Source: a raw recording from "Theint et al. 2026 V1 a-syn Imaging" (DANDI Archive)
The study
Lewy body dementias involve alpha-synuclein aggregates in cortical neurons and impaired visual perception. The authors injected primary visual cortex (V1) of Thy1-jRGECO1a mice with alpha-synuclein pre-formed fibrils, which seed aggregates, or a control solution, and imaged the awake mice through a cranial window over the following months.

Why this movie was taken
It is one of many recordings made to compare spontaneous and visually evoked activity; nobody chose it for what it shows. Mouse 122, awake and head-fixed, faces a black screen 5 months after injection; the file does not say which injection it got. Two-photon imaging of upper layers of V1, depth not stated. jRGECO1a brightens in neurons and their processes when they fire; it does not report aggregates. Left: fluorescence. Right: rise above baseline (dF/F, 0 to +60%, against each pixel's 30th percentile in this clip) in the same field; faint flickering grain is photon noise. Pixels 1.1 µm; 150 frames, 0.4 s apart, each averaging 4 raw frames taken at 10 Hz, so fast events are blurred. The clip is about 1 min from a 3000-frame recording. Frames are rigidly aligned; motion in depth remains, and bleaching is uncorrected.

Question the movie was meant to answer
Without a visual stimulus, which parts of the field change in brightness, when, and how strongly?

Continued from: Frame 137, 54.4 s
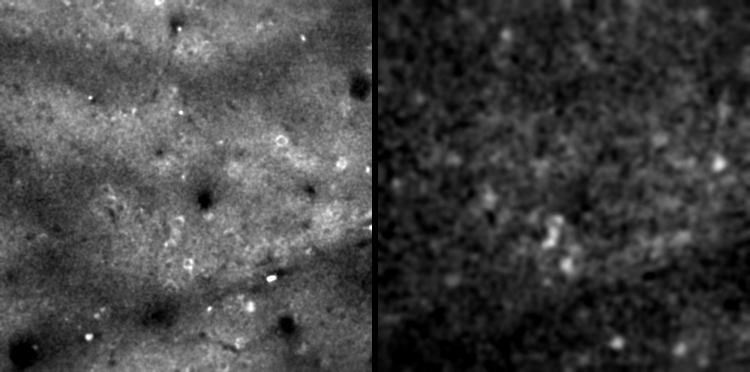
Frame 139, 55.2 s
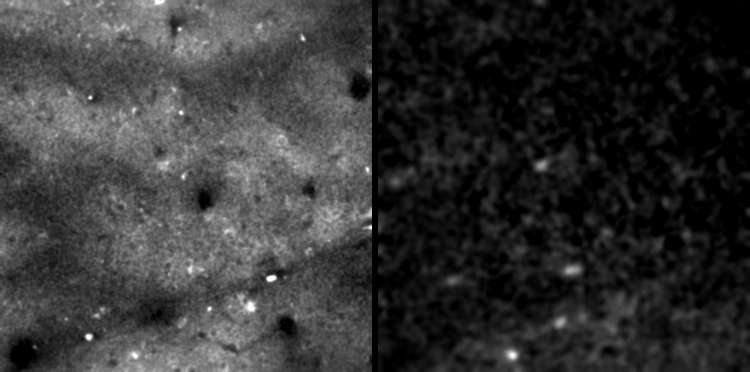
V1's broad neuropil rise fades above the lower vessel, weaker by 54.8 s and close to baseline across most of the upper and mid-field by 55.2 s, while tissue beyond the vessel stays about 10% raised throughout. Waning shared input need not end everywhere at once, but the split at the vessel and the large mid-field ring's loss of its sharp outline at 55.2 s suggest that tilt or a depth shift contributes.

The ring soma just above the vessel is still raised at 54.8 s, when the small body touching it flares to about 50%. By 55.2 s the ring's signal has dropped to near 10% while the body keeps most of its own as an irregular, flattened patch. Two neighbouring cells with different calcium courses would look like this, and so would a plane sliding from one to the other. The two touching somata beside them shrink to a faint streak by 54.8 s and then vanish, so focus or clearance ended their signal.

A compact lower-edge cell, modestly raised at 54.8 s, is strongest at 55.2 s. It is the one that flared at 52.8 s, so repeated firing is plausible, but its body also emerges in the fluorescence as other lower-edge cells disappear, so it may have moved back into focus.

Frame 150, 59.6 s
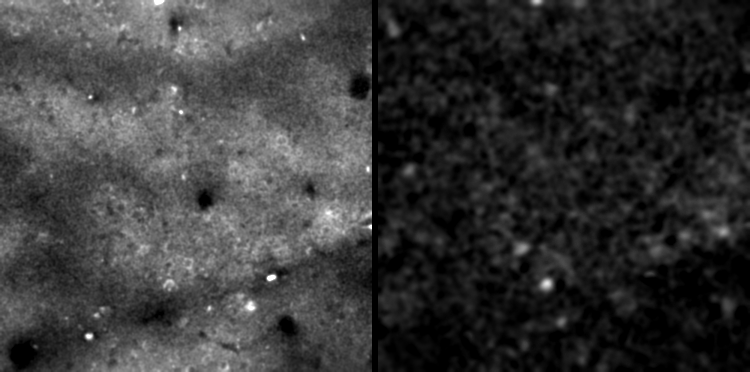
V1 stays sparsely active while the tissue probably keeps moving through the focal plane. The small, flattened body just above the lower vessel keeps a signal near 30% from 56.0 to 57.2 s, as neuropil falls below baseline above the vessel and then rises there by 7%. Repeated spikes in that body, rather than in the ring soma beside it, could hold its calcium up. A compact mid-field cell is weak at 56.0 s and bright at 56.8 s, when several other somata join. By 57.6 s nearly all are faint or lost and the neuropil has fallen to baseline or below. Clearance allows this, but focus remains a rival.

Neuropil rises again on both sides by 58.4–58.8 s as the large mid-field ring regains its outline with little dF/F rise, favouring movement. The ring soma touching the flattened body brightens to about 30% at 58.8 s. By 59.6 s it is still outlined but much dimmer, which fits calcium clearance, while a neighbouring ring closer to the vessel becomes the brightest cell there. That neighbour could be firing, but its outline was not evident at 58.8 s, so refocusing may contribute. Tissue beyond the vessel has fallen to about 2% while tissue above stays 6% raised, consistent with tilt.

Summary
V1 pyramidal neurons and their neurites admit calcium when they spike, and jRGECO1a brightens until that calcium is cleared, with a half-decay of only 110–180 ms in anesthetized mice of related lines (PMC6181368). Without a stimulus, ongoing cortical, thalamic and arousal-related input should drive this firing. Over a minute, the tissue showed brief, scattered soma signals on a neuropil that rose and fell widely, with no sustained wave. Single cells stood out at 15.2–16.0, 35.2, 37.6, 40.8 and 44.8 s, groups at 5.2, 14.0, 32.4–32.8 and 42.8–43.6 s. Neuropil surged at 5.2–5.6, 15.2, 43.6, 46.0, 49.6–50.0 and 54.4 s, by 11–16% above the lower vessel at each peak.

The imaged depth probably changed throughout. Ring somata appeared and vanished in groups, most strikingly at 46.0–46.4 s, and a pair of cells lit together whenever similar fine structure returned. Rapid dimming does not itself show movement, since the sensor clears within a frame or two. The movie gives a mixture of likely spiking and refocusing. It shows neither which injection was given nor any aggregates.

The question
The movie answers this partly. Somata changed most strongly: cells along the lower vessel reached the top of the +60% scale at 5.2–5.6, 13.6–14.0, 15.2–15.6, 32.4–32.8 and 42.8–43.6 s, and others flared at the lower edge (20.0, 24.4, 35.2, 37.6, 40.8, 52.8 s), in the mid-field (20.8, 34.0 s) and in the upper corner (44.8, 47.6 s). Neuropil changed less but widely, usually on both sides of the vessel together; it was nearly one-sided at 15.2 and 46.0 s. Where and when brightness changed is clear; how much was firing is not. At 46.0–46.4 s many rings sharpen as tissue above the vessel goes from 16% above baseline to 8% below it, which calcium alone should not do. The lower-edge cell that flares at 35.2, 37.6 and 40.8 s is the best candidate for spiking: it keeps its shape, and its flares follow neither neuropil nor any detectable return of structure. The upper-corner soma is the next best.

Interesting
1. Two somata along the lower vessel brighten together again and again (5.2, 14.0, 28.8, 32.4, 38.0, 43.6, 52.0 s; correlation 0.87), and fine structure away from them matches between those times more than chance predicts. A revisited depth is more likely than co-firing, though shared activity could also alter fine structure. A ring soma beside one of them, bright at 15.2–16.0, 42.4–43.6 and 59.6 s, shows a weaker link. Fast volumetric imaging with a calcium-independent fluorophore would separate these.

2. Tissue on opposite sides of that vessel mostly changes together (correlation 0.63): when both sides changed by more than 2% between frames, they went the same way 55 times and opposite ways 6 times. The exceptions probably reflect tilt or vessel movement rather than a functional boundary; I am moderately confident. In mouse V1, axial shifts of a few microns strongly change bouton-sized structures but alter somata less (PMC7318612), so neuropil is vulnerable. Tracking vessel diameter, pupil and running alongside depth would test this.

3. Several intense specks vary by only about 10% through the surges, which argues against changing laser power, while one in the upper field slowly varies about fourfold, probably with depth. The steady ones could be sensor trapped in lysosomes, as reported in these mice (PMC6181368), autofluorescent deposits or vertically extended processes; their identity is a guess. Depth stacks, emission spectra and later staining for lysosomes and phosphorylated synuclein, compared with control mice, could identify them.

